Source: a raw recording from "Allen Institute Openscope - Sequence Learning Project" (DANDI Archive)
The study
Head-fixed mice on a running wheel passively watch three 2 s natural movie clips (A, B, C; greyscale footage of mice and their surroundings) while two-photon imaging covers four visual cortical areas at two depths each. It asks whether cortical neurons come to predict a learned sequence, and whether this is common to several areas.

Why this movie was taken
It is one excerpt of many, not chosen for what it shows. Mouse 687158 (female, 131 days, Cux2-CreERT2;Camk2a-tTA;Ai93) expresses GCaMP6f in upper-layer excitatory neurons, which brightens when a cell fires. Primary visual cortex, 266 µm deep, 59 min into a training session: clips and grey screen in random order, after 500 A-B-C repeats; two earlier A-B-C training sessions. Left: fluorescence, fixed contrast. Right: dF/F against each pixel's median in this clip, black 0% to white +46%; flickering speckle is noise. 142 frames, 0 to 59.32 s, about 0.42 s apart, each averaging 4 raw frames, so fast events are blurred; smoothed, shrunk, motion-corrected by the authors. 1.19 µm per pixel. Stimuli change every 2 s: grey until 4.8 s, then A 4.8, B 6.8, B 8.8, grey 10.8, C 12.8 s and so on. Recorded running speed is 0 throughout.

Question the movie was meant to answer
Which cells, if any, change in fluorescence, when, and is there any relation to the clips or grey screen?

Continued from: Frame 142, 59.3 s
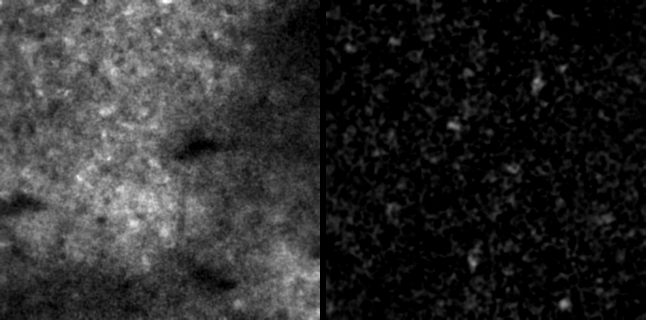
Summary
Pyramidal neurons in this sheet of visual cortex, near the border of layers 2/3 and 4, combine visual and recurrent input. Spiking lets calcium in, and GCaMP6f brightens, then dims as calcium is cleared. Throughout the minute firing was sparse: a few cells rose above a quiet background, usually for under a second, before others took over.

Two neurons fired soon after A's onset (5.0 to 5.5 s), two neighbours late in the first B (8.0 s), and others under grey (11.8 to 12.6 s) and around C (13.5 to 14.3 s). The largest single event, from 25.2 s, came under grey and lit a left-edge neuron and its probable dendrites; its body was near baseline only by about 32 s. Wide recruitment came about 1.0 to 1.6 s into B (8.4, 19.8, 48.0, 52.2, 58.1 s) and sometimes into A (32.0, 36.2, 44.2 s). Firing nearly stopped under grey at 45.4 s. By 59.3 s only faint sources remained. Field-wide fluorescence was on average lowest under grey and highest in B, fitting visually driven neuropil (known in mouse V1, PMC5519560), although single swings also occurred under grey.

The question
Individual neurons clearly change, and there is a relation to the stimuli, though a loose one for most cells. Late in a clip about 12 sources were active in B, 8 in A and 7 in C, against 3 under grey; the late-B excess exceeds what shuffled labels give and appears in an earlier session of the same mouse. Some cells recur late in B: a bottom neuron in the last three Bs, a left-side cell at 40.0, 52.2 and 58.1 s, and one of the 8.0 s pair again at 52.2 s. None fired in every B. One lower-right neuron rose in most grey periods and in no clip, apart from decay. By contrast, the two A-onset cells stayed silent at later A onsets, and several rises preceded the switch they might be credited to. Nothing shows prediction or learning; with only five to eight complete showings of each clip, that needs the whole session and earlier sessions.

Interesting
1. Clip B recruits scattered cells late, but only part of the set each time, and the last three Bs (48.0, 52.2, 58.1 s) share more cells with each other than with most earlier Bs. Late clip features could drive them while response strength varies or excitability drifts; V1 firing in repeated natural movies is known to come in precisely timed episodes of variable strength (PMC8397750). Confidence is moderate. Test with every B in the session, traced cells, and pupil and eye position.

2. One lower-right neuron fires under grey (1.3, 12.2, 26.5, 33.7, 46.7, 53.9 s), usually 0.5 to 2 s after grey begins, and not during clips except as decay. It may be released from suppression by contrast, or prefer uniform luminance. Confidence is moderate that it prefers grey, low for the cause. Compare clip offsets with long grey periods across the session.

3. The left-edge neuron stayed raised for several seconds after its processes faded (27.3 to about 32 s), starting under grey. It probably kept firing, though a large calcium load or slow buffering could contribute. Confidence is moderate for the slow decay, low for its cause. Compare its decay with its other events in full-rate traces; targeted electrical recording in similar cells would separate spiking from slow clearance.

